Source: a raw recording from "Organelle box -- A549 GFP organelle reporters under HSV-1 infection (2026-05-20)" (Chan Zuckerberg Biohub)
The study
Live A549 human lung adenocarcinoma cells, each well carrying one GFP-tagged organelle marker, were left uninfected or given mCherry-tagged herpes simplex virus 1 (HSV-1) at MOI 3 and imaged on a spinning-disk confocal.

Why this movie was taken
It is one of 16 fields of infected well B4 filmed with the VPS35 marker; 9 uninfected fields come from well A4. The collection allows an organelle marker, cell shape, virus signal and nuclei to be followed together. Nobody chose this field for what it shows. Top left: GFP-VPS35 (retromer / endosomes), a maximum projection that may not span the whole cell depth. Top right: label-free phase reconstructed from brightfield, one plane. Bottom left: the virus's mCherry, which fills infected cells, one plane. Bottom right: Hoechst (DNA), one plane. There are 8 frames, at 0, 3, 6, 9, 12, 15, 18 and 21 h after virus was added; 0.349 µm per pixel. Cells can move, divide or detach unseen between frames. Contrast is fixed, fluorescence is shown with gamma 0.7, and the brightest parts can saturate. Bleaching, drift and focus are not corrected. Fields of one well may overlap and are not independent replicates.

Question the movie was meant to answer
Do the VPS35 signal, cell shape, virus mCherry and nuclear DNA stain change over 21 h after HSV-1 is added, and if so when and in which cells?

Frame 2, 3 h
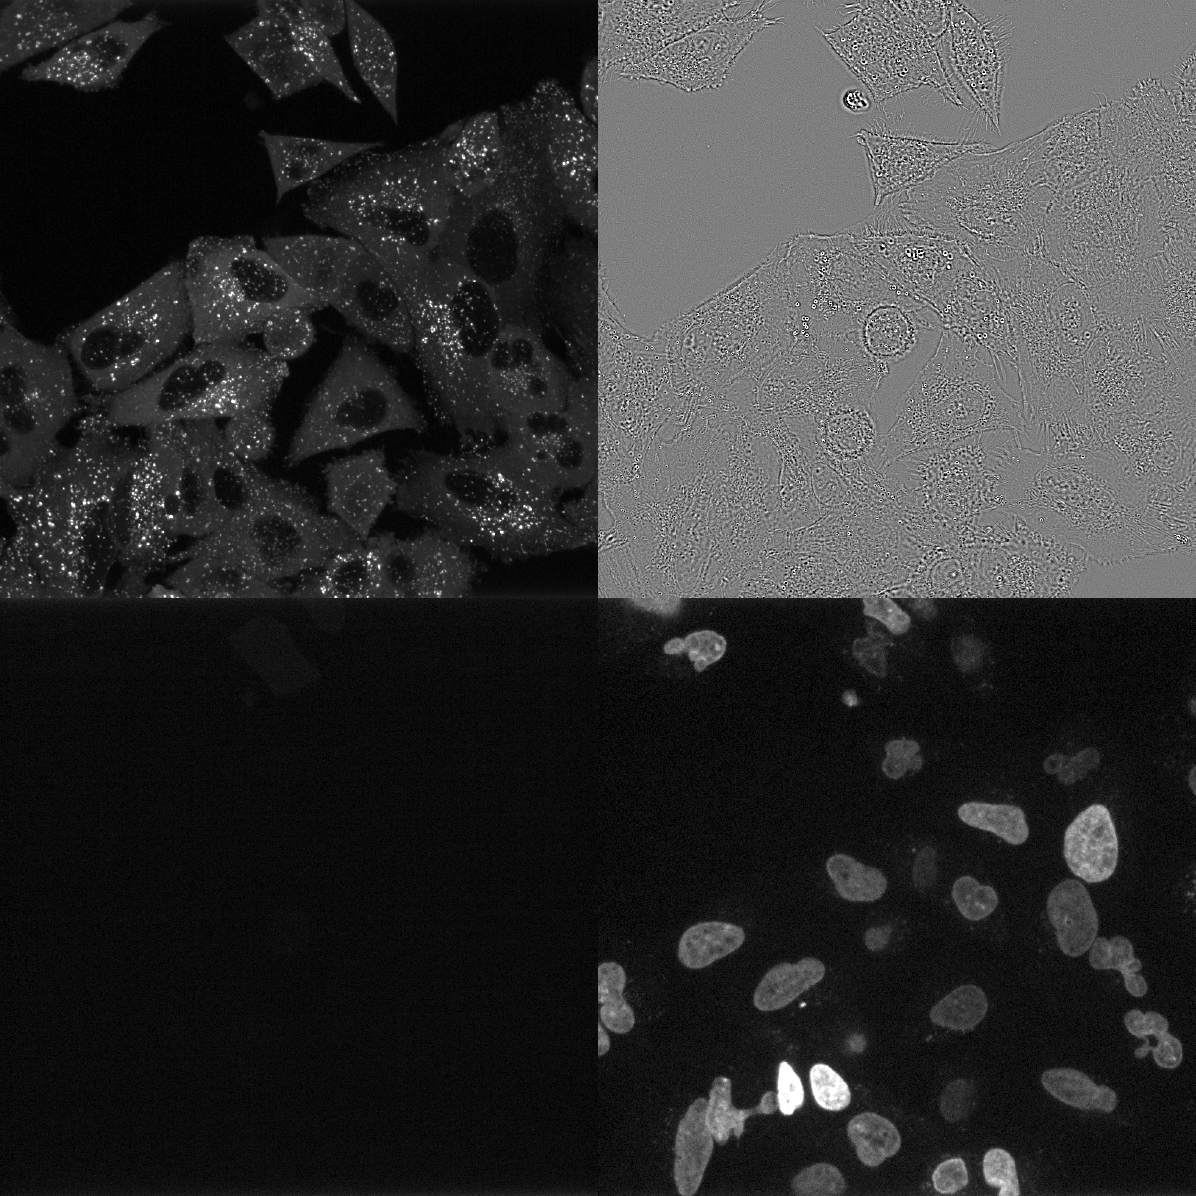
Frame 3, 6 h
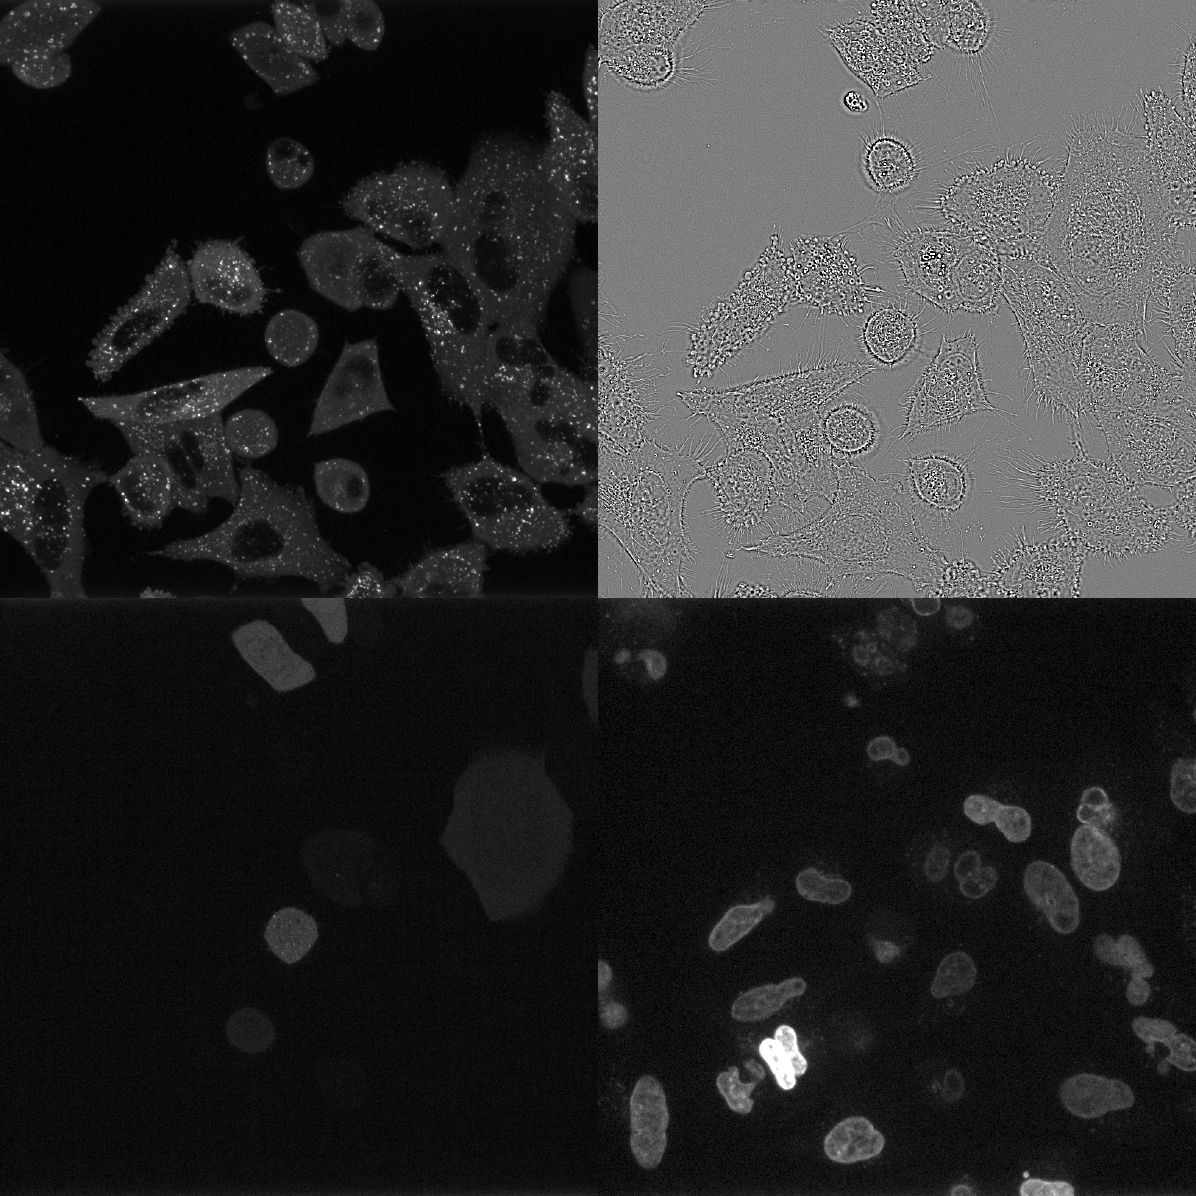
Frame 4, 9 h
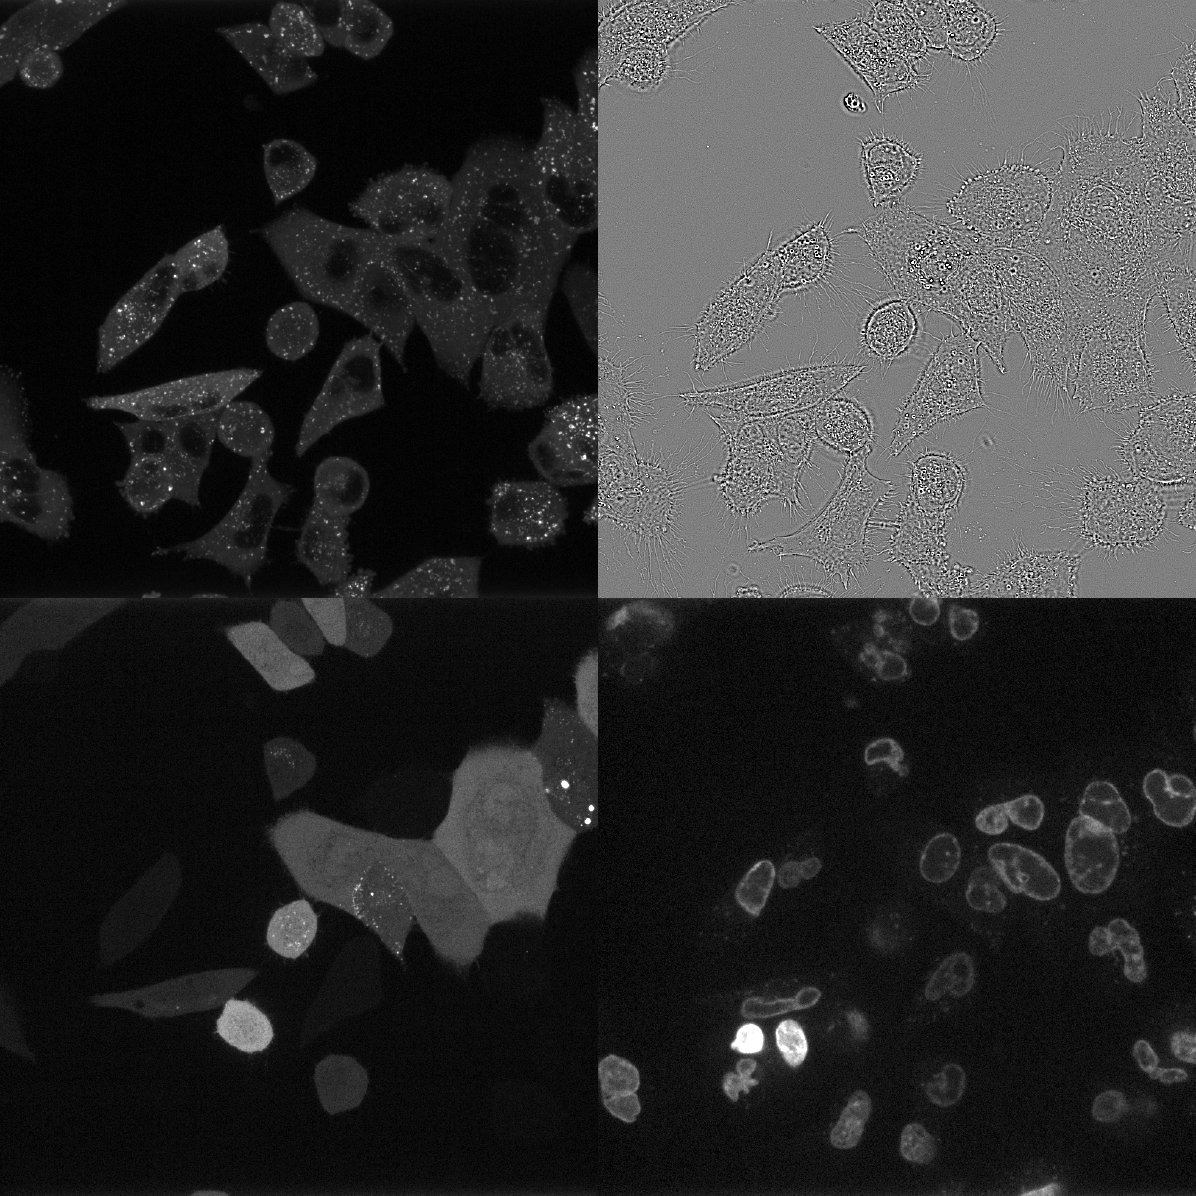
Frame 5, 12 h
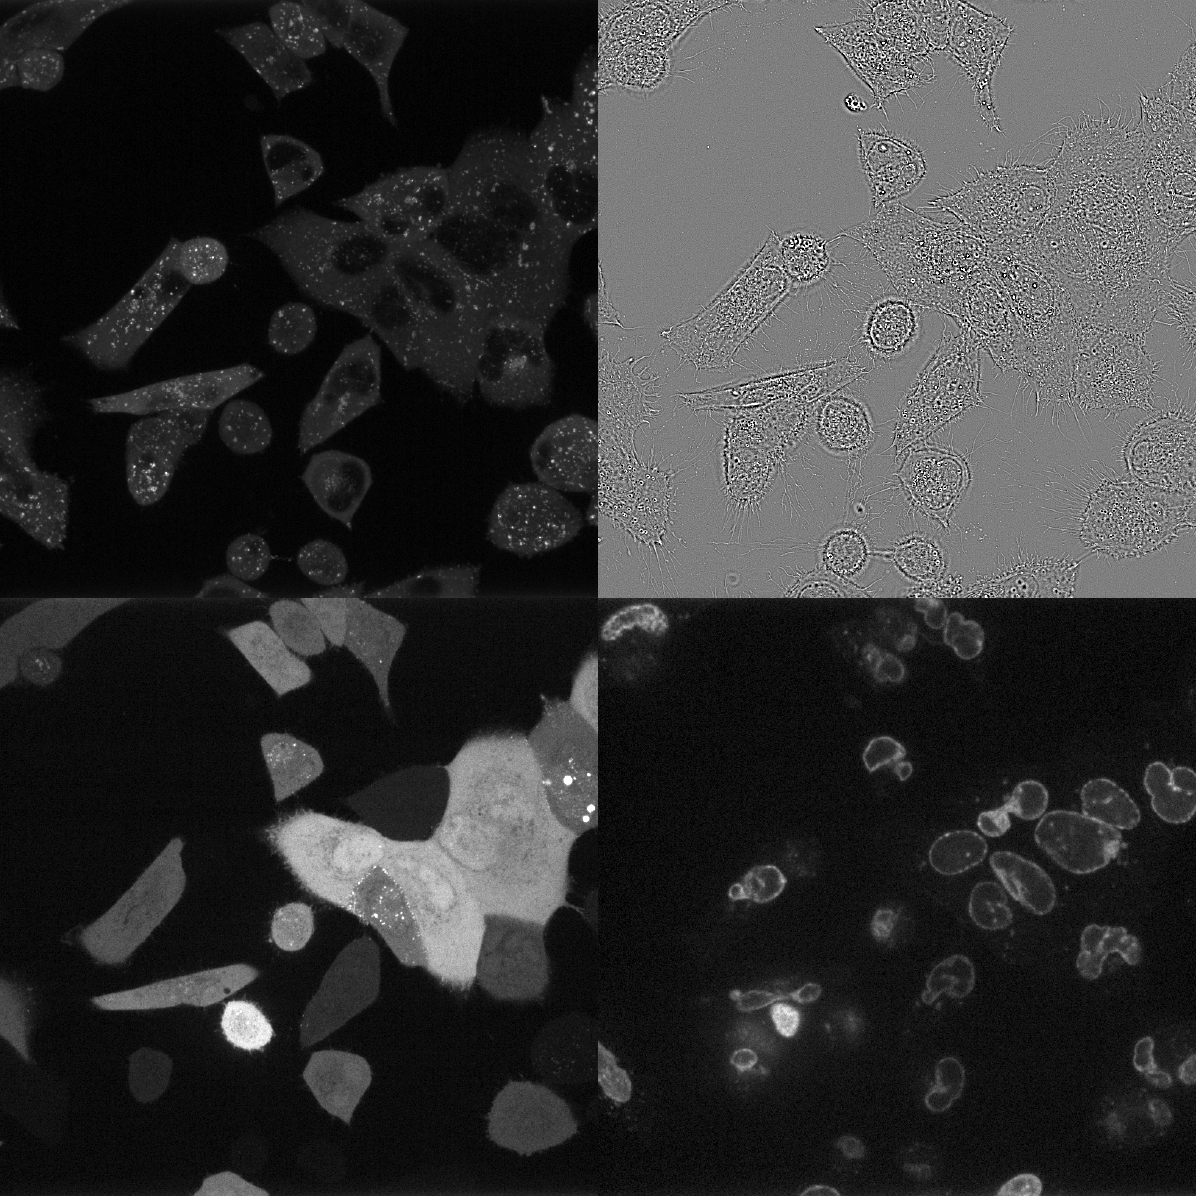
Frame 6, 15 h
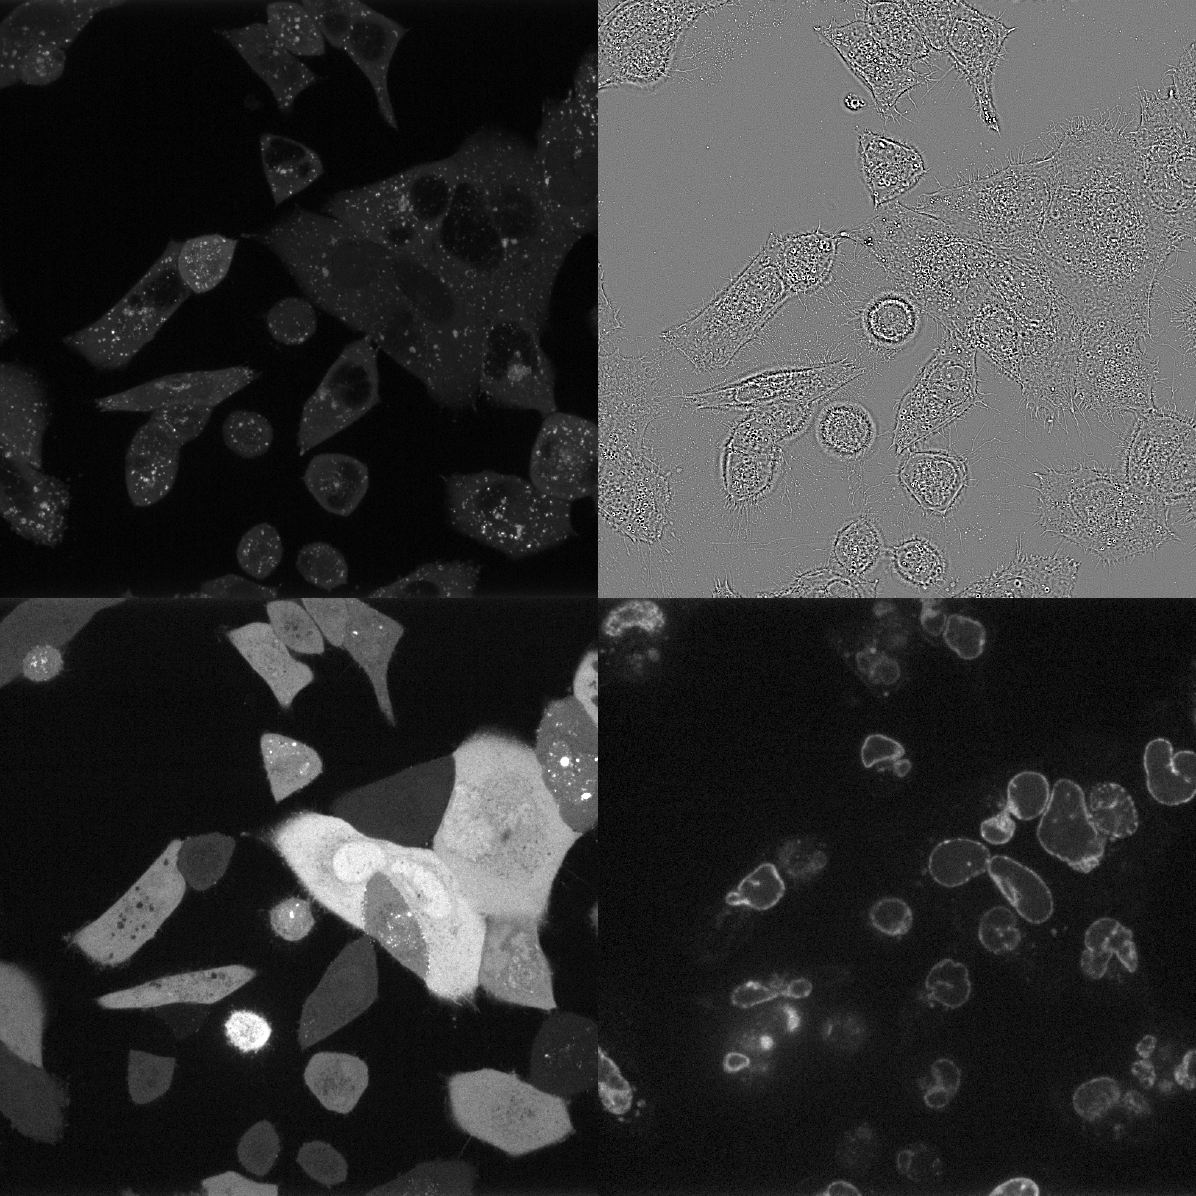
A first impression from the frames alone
Probable fusion comes before strong viral expression, and the fused cells then become the brightest spread cells. Seen: at 6 h the central cell is barely mCherry-positive and its puncta-rich neighbour is dark. At 9 h one evenly filled body holds both nuclei, and its mCherry then climbs about 3.6-fold by 12 h. The large flat cell, which probably took in a neighbour by 6 h, is the other leader. Known: HSV-1 fusion needs viral glycoproteins, which are made in quantity later, although incoming particles can also carry them to the membrane. Inference: fusion may use early or input glycoprotein, and adding a fresh nucleus and cytoplasm may boost viral output. The reverse is also possible, with strong expressers being the cells that fuse.

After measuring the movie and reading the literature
Herpes-infected cells appear to merge early
In two of four infected fields, three lung cells given herpes virus appear to have merged with a neighbour between 3 and 9 hours, two of them while the viral glow was still faint, but merging did not reliably make the glow rise faster.

What is missing comes first. Membrane continuity, the moment of fusion and its viral cause cannot be tested with 3 h frames and no membrane marker. The one testable causal idea, that fusion speeds viral expression, came out against a general effect.

The observation itself is in the pixels. At 6 h the central left cell is faint (10.7) and its VPS35-rich neighbour nearly dark (2.3); at 9 h both nuclei lie in one outline at 170 and 154, and at 12 h at 593 and 593. The largest step inside is 1.16-fold, against 1.33, 1.70 and 13-fold at three real borders. A third cell against the body keeps its border.

Fusion before strong expression rests on two other bodies. The large flat cell is best: at 3 h two mCherry-dark cells have diffuse VPS35-GFP of 92 and 34, and at 6 h both parts read 53.9, with even mCherry of 30 and 28, about 5-6% of plateau. Two channels thus agree. In field B4_3 separate dark cells at 3 h become a three-nucleus outline at 6 h, but mCherry is still graded (6.3 to 13.6) and GFP uneven, so this case is weaker. For the central body the order is unknown, because fusion and the rise to about 22% of plateau fall in the same interval, and its GFP was equal beforehand. The count is three likely bodies in two of four infected fields from one well, with one equivocal corner body in B4_13 and none clear in B4_14. The uninfected field lacks mCherry and also shows paired nuclei, so it is no equal control.

Against signal-matched unfused cells, the four bodies, including the equivocal one, grew 1.42, 1.09, 1.27 and 0.63 times expectation at 6-9 h and 1.87, 1.17, 1.14 and 0.68 at 9-12 h (p = 0.25, 0.36). A rounded cell was brighter at 12 h, and three spread cells passed the large cell by 21 h. Neighbours can also converge without fusion, and some unfused cells in B4_14 rose as fast.

The record says nothing of fusion, strain or promoter. The nearest opened paper shows HSV-1 ANG path particles fusing CHO-nectin-2 cells without viral protein synthesis; another calls fusion rare without mutations or drug. What remains is a credible, small instance of HSV-1-associated fusion, early in two bodies, with no demonstrated effect on expression.

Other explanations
1. Independent infection of a touching neighbour with coincidentally equal mCherry (about 12% for central; unlikely for the large cell, where GFP equalises too). FOR: borders between neighbours fade later (B4_13 chain 2.34x and 1.65x at 9 h to about 1.2x; central to large 1.16x at 12 h), and in B4_14 unfused cells of 6.5 and 8.5 at 6 h reached 125 and 225 at 9 h, so a fast independent rise is possible. AGAINST: equality at the first bright frame; no border.

2. Overlap or undercrawling (about 8%). FOR: VPS35 is a projection. AGAINST: mCherry and Hoechst are single planes with both nuclei in the filled outline, and a cell that does lie against or over the body has a sharp border.

3. Existing binucleate cell, or identity lost between 3 h frames (about 12% large cell, 20% B4_3). FOR: paired nuclei without obvious VPS35 border in uninfected A4_8; large changes in shape; B4_3 values graded at 6 h. AGAINST: separate outlines at 3 h, GFP averaging to an intermediate value in the large cell.

4. Reverse order, strong expressers fuse. Open for the central body; disfavoured in the two bodies joined at 6 h with faint mCherry.

5. Size alone. A mononucleate-looking large cell in B4_14 reads 23, 163, 240, 285: similar to fused bodies at 9 h, lower at 12 h. One cell only.

6. Display artefact. Gamma was undone, no saturation, stable background; not the cause.

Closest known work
NEAREST, opened by passages: PMC1779275. HSV-1 ANG path fuses CHO-nectin-2 cells from 30-45 min, and by 3 h with cycloheximide, so particles of some syncytial strains fuse cells without viral protein synthesis. Same: fusion before viral expression. Differs: special strain, engineered CHO cells, MOI 50, fixed endpoint, no reporter.

Others:
- PMC5962101 (opened by passages): fusion is rare in HSV-1 infection; mutations in four genes, or salubrinal with wild type, give syncytia in Vero by 12 h. Differs: drug or mutants, endpoint.
- PMC5671993 (opened by passages): mCherry HSV-1 single-cell time-lapse; onset varies by more than 3 h. Same: reporter heterogeneity. Differs: passages returned do not treat cell-cell fusion.
- PMC5676043 (opened by passages): cell cycle, density and motility predict HSV-1 reporter onset; no fusion in passages read.
- PMC13556964 (review, opened by passages): syncytial gB, gK, UL20 mutations.
- PMC10892784 (opened, only references returned; abstract seen): hyperfusogenic ANG gB.
- PMC13465643 (abstract only): PPRV syncytia reported to promote replication; different virus.

LEFT AS NEW: only that 2 bodies in A549 cells look joined by 6 h with a faint reporter. No paper found in the searches made here compares per-cell HSV-1 reporter slope before and after fusion, but this record found no slope effect either.

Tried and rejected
- 'Fused cells rise faster': matched regression, 4 fused against 19 and 37 unfused intervals, no group effect.
- 'Third nucleus joins the central body': that cell keeps its border and dimmer signal.
- 'Equal brightness proves fusion': neighbours converge later, so only the first bright frame is used.
- GFP mixing test: positive for the large cell; uninformative for the central body (already equal); incomplete for B4_3 at 6 h.
- Step test in B4_3 at 6 h: too noisy (1.33-1.42x), one path returned nan.
- Touching-pair count 0 of 17: partly circular because pairs were chosen by visible border.
- Paired nuclei alone: also seen in uninfected A4_8, so not counted.
- PROJECTION, AVERAGING, EXCERPTING: the VPS35 projection could blur borders and mix cells at different heights, so it is not used alone; mCherry and Hoechst are single planes. Disc averaging cannot create equal levels in the two halves, though it could hide thin seams. The 3 h spacing hides the moment of fusion and could hide a swap of cells. Single-plane mCherry could miss a border above or below.
- ROIs and the fused/unfused labels were assigned by hand, not blind; unnoticed fusions may sit in the unfused set.

